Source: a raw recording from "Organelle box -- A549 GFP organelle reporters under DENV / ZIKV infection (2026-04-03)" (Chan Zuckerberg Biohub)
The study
Live A549 human lung adenocarcinoma cells, each well carrying one of six GFP-tagged organelle markers, were imaged in 3D every 6 h on a spinning-disk confocal in two uninfected wells, one dengue-infected well and one Zika-infected well.

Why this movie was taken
It is one of 17 uninfected control fields for the PNPLA2 marker (this one in well B3), for comparison with the infected wells; it was not chosen for what it shows. Left: GFP-tagged PNPLA2, a lipid droplet marker, as a maximum projection that may not span the full cell depth, reduced in size and shown at gamma 0.7; the brightest parts can saturate. Right: label-free phase of the same field, one plane, computed from brightfield. 0.352 µm per pixel. There are only 4 frames, at 0, 6, 12 and 18 h after the first, so cells can move, divide or detach unseen between them. No virus was added to this well. Display contrast is fixed across the set, with no correction for bleaching, drift or focus. Fields of one well may overlap and are not independent replicates.

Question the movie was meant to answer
Without virus, how do the PNPLA2 signal, and the number, shape and position of the cells, compare across the four time points?

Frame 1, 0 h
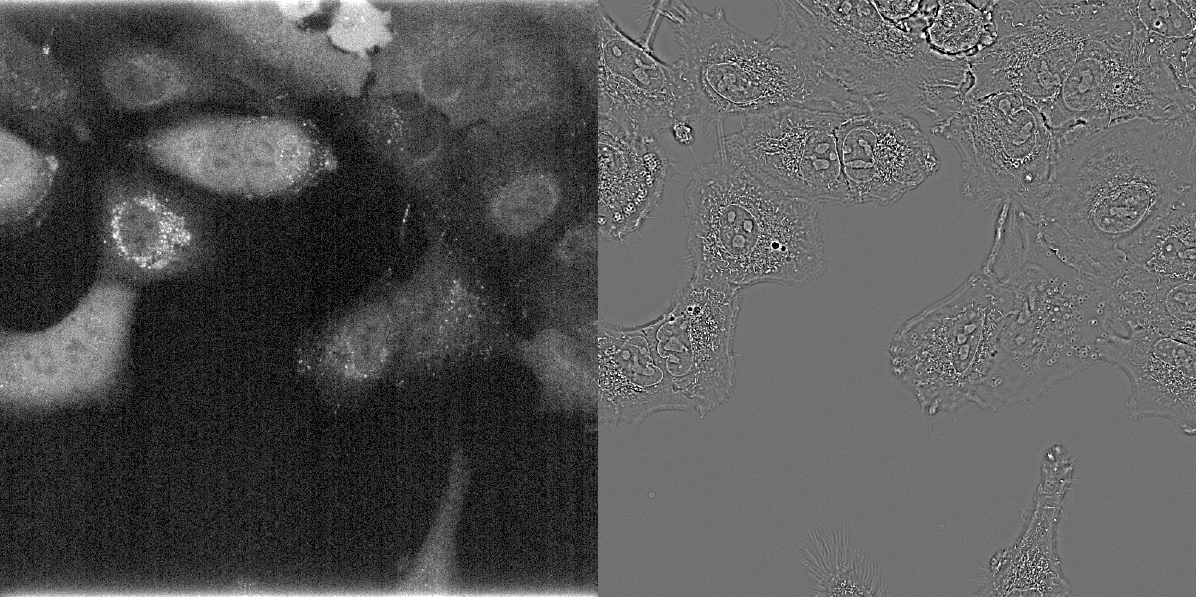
These are A549 lung adenocarcinoma cells, an epithelial line that stores surplus fatty acids as triglyceride in lipid droplets. PNPLA2 (ATGL) makes the first cut in that triglyceride. In other work it is recruited from ER and cytosol to the droplet surface, where ABHD5 activates it and G0S2 restrains it. Flaviviruses draw on these stores, so this virus-free well shows how much the marker and the cells vary on their own.

The cells form a loose, spread sheet beside open substrate, with an elongated cell lying alone in the gap. PNPLA2 differs sharply between neighbours. One cell packs it into bright puncta ringing the nucleus, probably enzyme on clustered droplets, while others hold it mostly as a diffuse pool with a few peripheral puncta. That pool also covers the nuclei, leaving darker patches that are probably nucleoli; it may be excess soluble protein or cleaved GFP, though projection adds cytoplasm above and below. Uneven tag expression and real differences in lipid storage could both contribute.

Two similarly bright cells meet along a straight border with their nuclei close by, so they are probably recent sisters. The very bright rounded cells at the sheet's upper edge could be mitotic or dying; one frame cannot decide.

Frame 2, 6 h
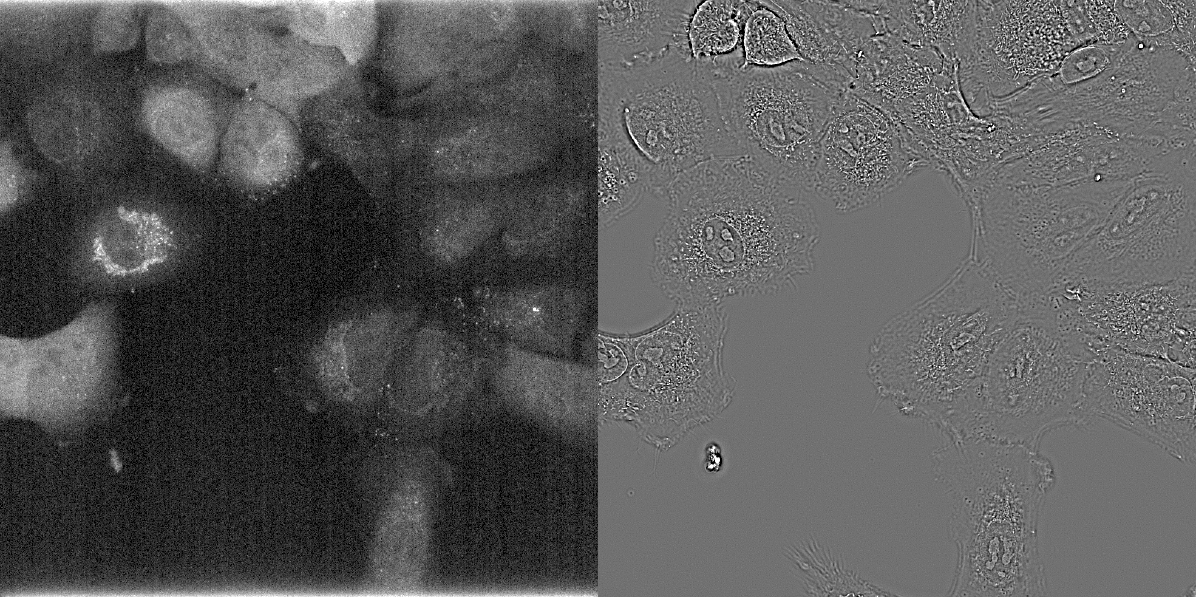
The sheet keeps remodelling without virus, while each cell largely keeps its own PNPLA2 pattern. In the puncta-rich cell, PNPLA2 still hugs the nucleus, but the ring has opened on one side into a denser crescent. Its droplets have probably been regrouped, perhaps by microtubule transport, though a different nuclear tilt could also open the gap. The persistence over 6 h favours a stable difference in expression or lipid storage.

The two bright neighbours have moved their nuclei apart and now show a dim cleft between them. This fits sisters separating after division; the same one still carries most of the peripheral puncta.

The lone elongated cell has broadened and reached the sheet, probably by crawling as the sheet edge also shifted. The very bright rounded cells at the top have given way to flatter bright cells, which favours mitosis over death if they are the same cells. Nearby, two rounded cells sit side by side, probably new daughters.

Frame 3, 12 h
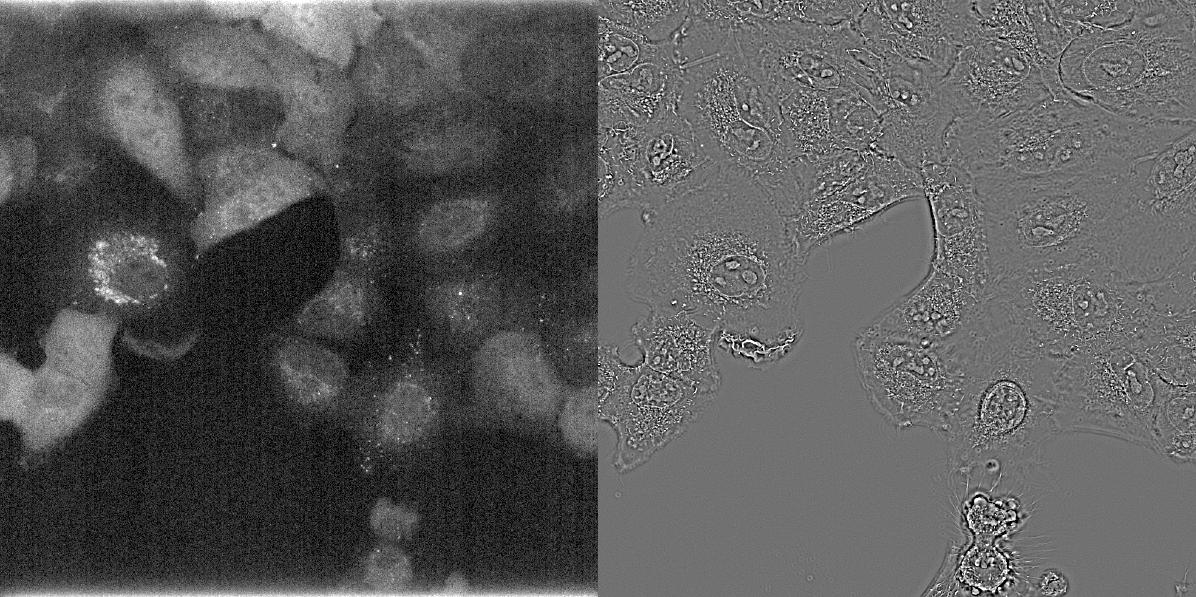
The sheet is advancing into the open substrate, and the space between its arms has narrowed to an inlet roughly 20 µm across at its tightest. A cell that is probably the bright neighbour with the peripheral puncta has stretched into a wedge along a smooth, taut margin, probably held by contractile actin, and a few puncta remain. Its presumed sister is harder to follow: the elongated bright body beside it holds two nuclei on either side of a thin border, so it could be a binucleate cell, a new pair, or even the original pair.

The puncta-rich cell has spread into a broad, thin lamella. Its three nucleoli show that the nucleus has turned by about 60°, but the dense PNPLA2 mass now lies on the opposite side, so the puncta probably also moved around the nucleus. Below it, a phase-dense fold carries diffuse PNPLA2 without obvious puncta, possibly a thick ruffle of cytoplasm.

Where the formerly lone cell lay, two rounded bodies joined by a narrow neck sit amid radiating retraction fibres. This is the form of a cell in cytokinesis; the blebs on one body do not argue against it, since other cells often bleb as they divide. Just above, a cell has drawn into a compact, sharply outlined body without distinct nucleoli, leaving PNPLA2 puncta scattered around it, and may be entering mitosis. The rounded pair at the top is gone, and flat cells occupy that area, consistent with daughters respreading.

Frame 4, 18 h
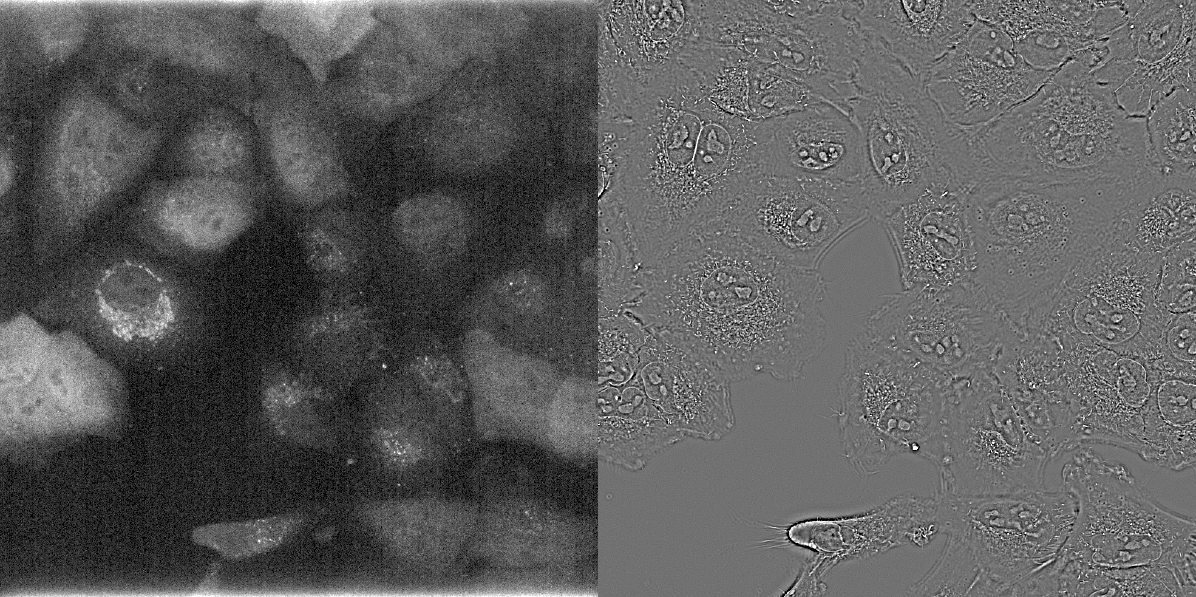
Without virus, the sheet keeps spreading, and cells now cover nearly 90% of the field, up from about three quarters at 12 h. PNPLA2 patterns stay cell-specific. In the puncta-rich cell, the dense mass has shifted about 120° around the nucleus and caps the side facing open substrate, with a thin line of puncta tracing the rest. The nucleoli have kept their orientation since 12 h, so nuclear rotation in the plane does not explain this shift. Clustered droplets probably moved around the nucleus as the cell did, though PNPLA2 could also have redistributed among droplets. The fold below it is gone and a broad lamella remains, which suits a transient ruffle.

Flat, nucleated cells now occupy the area of the necked pair, as expected if cytokinesis finished and the daughters spread, though the 6 h gap hides their identity. Nearby, an elongated cell ends in a thick, blunt tip with fine fibres, probably a retracting end. Above them, cells gather PNPLA2 puncta beside their nuclei. Two of these nuclei flank a border where the compact cell lay at 12 h, so they probably belong to its daughters.

The bright two-nucleus body has spread with its nuclei still abutting. The inlet has narrowed to a few micrometres at its tightest, and its taut wedge cell has apparently become more compact. Marker heterogeneity, puncta repositioning and shape change thus all occur without infection.

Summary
A549 cells store triglyceride in lipid droplets, where PNPLA2 starts its breakdown. In this uninfected sheet, PNPLA2 patterns differed more between cells than they changed within the best-tracked one. That cell kept bright perinuclear puncta throughout: a ring at 0 h, an open crescent at 6 h, then a dense mass that swung to the opposite side by 12 h and about 120° round the nucleus by 18 h. Its nucleoli show that the nucleus turned about 60° between 6 and 12 h but hardly at all from 12 to 18 h, so the puncta probably moved relative to the nucleus. The bright cells at the left edge instead kept a mostly diffuse pool reaching into the nuclei.

Meanwhile the sheet spread into open substrate. Two presumed sisters moved their nuclei apart between 0 and 6 h, and the lone cell broadened and joined the sheet. By 12 h the sheet's arms bordered a taut-edged inlet, which narrowed by 18 h. Where the lone cell had been, two bodies joined by a neck at 12 h show a cell in cytokinesis. Rounded cells at 0 and 6 h were followed by flat cells in or near the same area, which also fits division.

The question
The movie answers this partly. All four frames show diffuse and punctate PNPLA2 patterns side by side, with no sheet-wide switch between them. The puncta-rich cell shows how far puncta move within one cell. Some cells nearer the open edge have clustered puncta beside the nucleus at 18 h, but their identities are uncertain.

By eye, nuclei in the field rise from about 22 at 0 h to about 36 at 18 h; overlapping and edge cells make these counts approximate, and division and migration into the field both contribute plausibly. Cells spread from about 63% of the field to 70%, 74% and 88%. Small intensity changes are not interpretable, because cell thickness, bleaching and focus are uncontrolled. One field cannot set the well's variability or show a virus effect.

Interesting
1. Many cells have granular cytoplasm in phase but diffuse PNPLA2. The granules may be mitochondria, lysosomes or droplets with little PNPLA2. The mismatch is fairly clear, its cause unknown. Neutral-lipid dye with PLIN2 staining, plus oleate loading, would tell whether droplets are absent or simply unoccupied.

2. The diffuse pool overlaps nuclei, with nucleolus-like areas darker (visible at the left edge at 0 and 18 h, and in the 0 h pair). It could be soluble PNPLA2, cleaved GFP or overlying cytoplasm. I am moderately confident that some is nuclear. Single optical sections, a GFP blot and PNPLA2 antibody staining would separate these.

3. At 12 and 18 h, a bright upper-left cell area holds two close nuclei with a line between them and evenly bright PNPLA2, much like the 0 h pair. This could be a new sister pair, a binucleate cell, or the 0 h pair displaced; a second division of one sister within 12 h would be fast for this line. Confidence is low. Imaging every 10 minutes with nuclear and membrane markers would show division and inheritance directly.

